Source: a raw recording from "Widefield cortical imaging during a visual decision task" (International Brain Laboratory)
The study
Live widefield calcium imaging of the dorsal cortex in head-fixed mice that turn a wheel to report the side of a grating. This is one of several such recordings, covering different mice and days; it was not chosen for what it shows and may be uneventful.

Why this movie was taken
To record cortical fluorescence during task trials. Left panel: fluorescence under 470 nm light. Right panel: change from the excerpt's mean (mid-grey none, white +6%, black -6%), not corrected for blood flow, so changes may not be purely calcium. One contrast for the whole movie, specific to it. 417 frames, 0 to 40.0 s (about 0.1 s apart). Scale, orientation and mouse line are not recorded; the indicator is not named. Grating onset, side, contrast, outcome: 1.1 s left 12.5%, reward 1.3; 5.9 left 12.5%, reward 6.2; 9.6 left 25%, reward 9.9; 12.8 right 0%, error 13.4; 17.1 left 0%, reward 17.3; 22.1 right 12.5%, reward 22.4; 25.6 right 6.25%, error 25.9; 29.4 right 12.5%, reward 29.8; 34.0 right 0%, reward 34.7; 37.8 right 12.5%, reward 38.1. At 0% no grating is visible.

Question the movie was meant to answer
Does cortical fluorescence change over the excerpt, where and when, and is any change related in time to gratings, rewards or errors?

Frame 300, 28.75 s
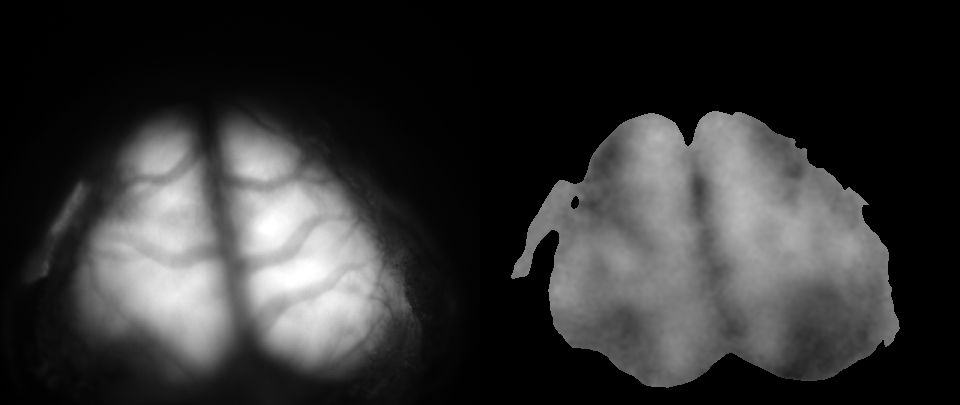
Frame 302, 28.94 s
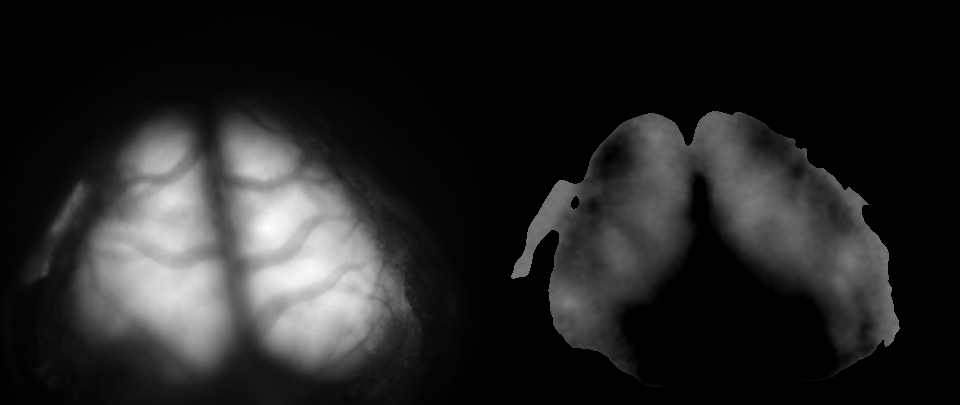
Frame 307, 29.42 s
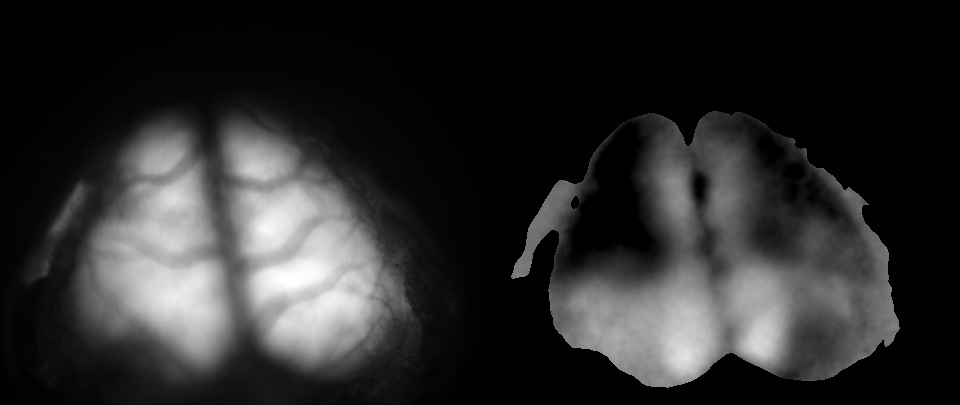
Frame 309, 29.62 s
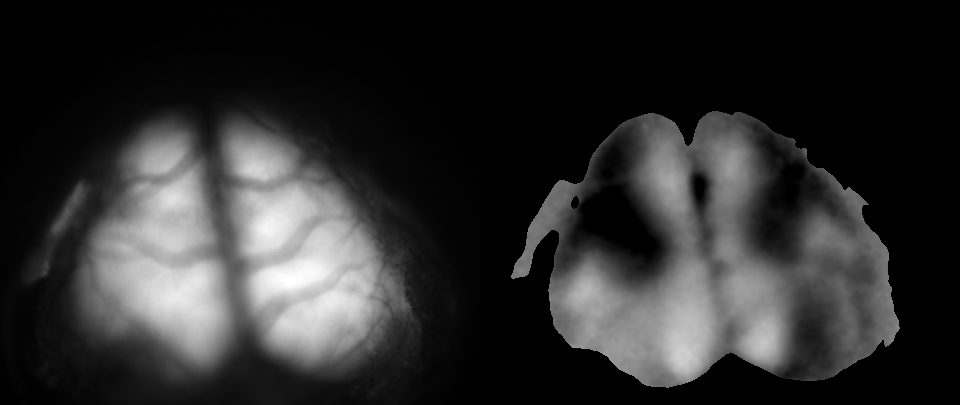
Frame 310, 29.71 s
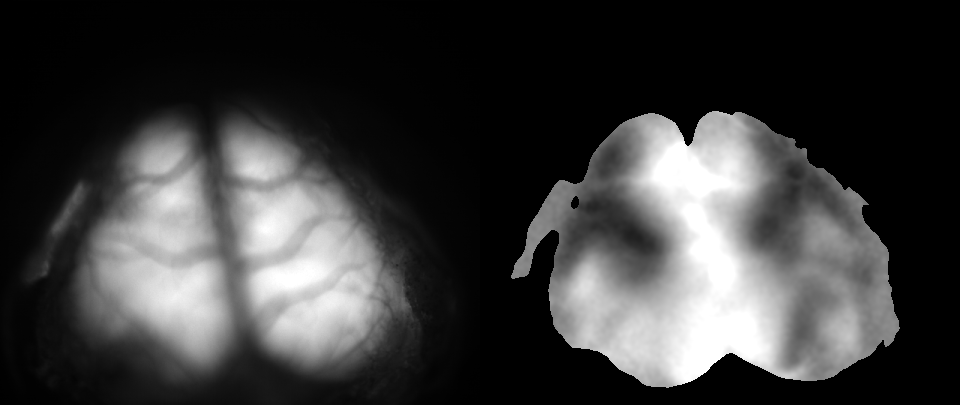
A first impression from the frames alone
Trial-locked dark-to-bright sinus flip, possibly an optical readout of body bracing. Frames: the frontal sinus goes from strongly dark to beyond +6% in one frame at 29.71 s, and a dark-to-bright step is reported on all ten trials regardless of side, contrast or outcome. The same beaded outline appears dark (4.52, 5.67, 17.12, 37.98 s) and bright (18.27, 19.33, 31.92, 38.85 s), so one fixed structure changes sign. At 38.08 s the brightening also runs along frontal veins. Known from other work: trunk muscle contraction can move the brain through venous pressure in the spinal canal. Inference: bracing for the turn could press the brain toward the dura and thin the blood layer in the sinus. Axial motion or defocus, and light scattered from active medial cortex into a dim vessel, remain alternatives.

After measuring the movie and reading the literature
Midline vein brightens when the mouse responds
The large vein along the top of the mouse's brain looks dark before most trials and brightens around the response in 58 of 62 trials from four mice, beyond nearby cortex in three of them; thinning of light-absorbing blood during movement is the likeliest cause, but neither blood nor movement was measured.

What could not be tested comes first. No calcium-independent frames, wheel, lick or body records, or pressure traces are in the excerpt, so the cause of this signal is open.

The signal itself is real. The superior sagittal sinus is generally dark before a grating and brightens around the response: 58 of 62 trials in six movies from four mice, and 10 of 10 in the main movie. In the unclipped 470 nm panel the frontal sinus goes from -6.9% to +10.3% between frames 309 and 310, probably nearer -5.7% to +8.5% after allowing for display scaling. That event is not a clean example, since medial cortex rose almost as much in grey levels; frames 396-397 are better. Excerpt-mean subtraction and clipping cannot have produced the step, but the roughly 0.1 s sampling limits how fast it can be said to be.

The stronger claim, that the sinus does more than neighbouring cortex, is narrower. The sinus step is larger than the flank's in 45 of 62 trials, and persists after regressing out the flank in five of six movies, failing in FD_24 (1 of 10, p=0.27). Moreover, twenty cortical components predict 58-97% of the sinus trace and leave almost no step. Those components can carry blood and motion too, so the test does not separate causes, but scattered cortical light remains a serious rival.

Movement is the likeliest organiser. The IBL task requires 400-700 ms of wheel stillness before each grating. The sinus is below its movie median then in 52 of 62 trials, but in only 5 of 12 for FD_36. Rises also occur outside trials. Some precede the outcome in slow trials (7 of 11), but five of those seven come from FD_24. In FD_21 brightness is sustained after rewards and usually brief after errors, as licking would give; FD_36 shows the reverse.

Simple image shift and blur are too small. The trough becomes shallower at nearly constant width, which fits less blood, though axial displacement would look similar. The nearest opened paper, PMC11931294, reports that locomotion lowers haemoglobin in veins draining into the sagittal sinus and suggests pressure compression. PMC12119086 attributes calcium-independent brightening at locomotion onset mainly to hemodynamic occlusion. What is left as new is a sub-second, single-trial version at the sinus itself in a wheel task. Body bracing is allowed but untested. The practical point is that uncorrected midline fluorescence here should not be read as calcium.

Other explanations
1. Scattered light from active medial cortex, about 0.22 as main cause. For: sinus-flank correlation 0.45-0.81, peak at zero lag, the component result above, and FD_24. Against: sinus grey step larger than flank in 45/62 trials; flank explains only 20-66% of variance and the residual step persists in 5/6 movies. Flanks sit 28-45 px away, so cortex nearer the sinus could still contribute.
2. Axial displacement or defocus, about 0.14. Against simple defocus: a 3 px blur changes the main-movie ROI by 2.3%, fitted defocus explains <0.25% SD. Out-of-plane displacement of the sinus relative to skull is not excluded. For some motion link: lateral shift and defocus together correlate with sinus minus flank, R2 0.09-0.49 (0.15 main, 0.49 FD_21).
3. Lateral pixel shift as artefact, about 0.03: predicted SD 0.2-0.5% against 4-8% observed.
4. Active vessel-wall constriction or slow neurovascular response, about 0.05: 0.1 s steps seem too fast; inference.
5. Grating, reward or error response, about 0.01 as sole cause: occurs at 0% contrast, on both sides and after errors, and outside trials. A tone contribution is not testable.

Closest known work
Nearest: PMC11931294 (Eyre 2025; opened). Same: midline venous blood falls at movement; compression by raised ICP suggested, not measured. Differs: treadmill, optical spectroscopy, draining and meningeal veins. Left as new: sub-second single-trial brightening of the sinus itself in a wheel task, in this limited search.
PMC12119086 (Yogesh 2025; opened): GFP brightens at locomotion onset, attributed mainly to hemodynamic occlusion; suspects a sagittal sinus contribution in ACC; names licking and chewing among the strongest drivers of brain movement. Differs: no wheel task or sinus trace in the passages read.
PMC4181491 (Gao and Drew abstract; opened): most dural vessels constrict in locomotion (-11.2%). Differs: two-photon diameters, not the sinus.
PMC12408363 (IBL; opened, passages): same task, sinus not mentioned there.
PMC4764666 (Gao and Drew 2016): not in the open collection. Garborg 2025 preprint: seen only as a citation, not opened.

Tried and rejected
Display and excerpting: right-panel clipping does not make the flip, since the left panel shows it, but percentages depend on panel scaling. Subtracting the excerpt mean sets what is called dark or bright; it cannot create a step in the left panel. No identical consecutive frames in any movie. The frame interval is about 0.096 s while IBL widefield is described at 15 Hz, so frames may have been resampled or dropped; 'one frame' means <=0.1 s at best, and faster oscillations may alias. Projection was not applied as far as the record says.
Measurements against my reading: FD_24 residual p=0.27; FD_36 pre-onset p=0.44 and more jitter before onset than after reward (4.66 against 2.60); component residual step near zero; frontal veins not regular; reward-error sustained index 0.57 (46) against 0.06 (14), p=0.04 uncorrected, reversed in FD_36 and overlapping in the main movie (0.87, 0.27); no clear lick-rate peak; early rises in slow trials come mostly (5/7) from FD_24.
Estimator check: synthetic shifts of 0.3 and -0.2 px were recovered. All ten searches used.

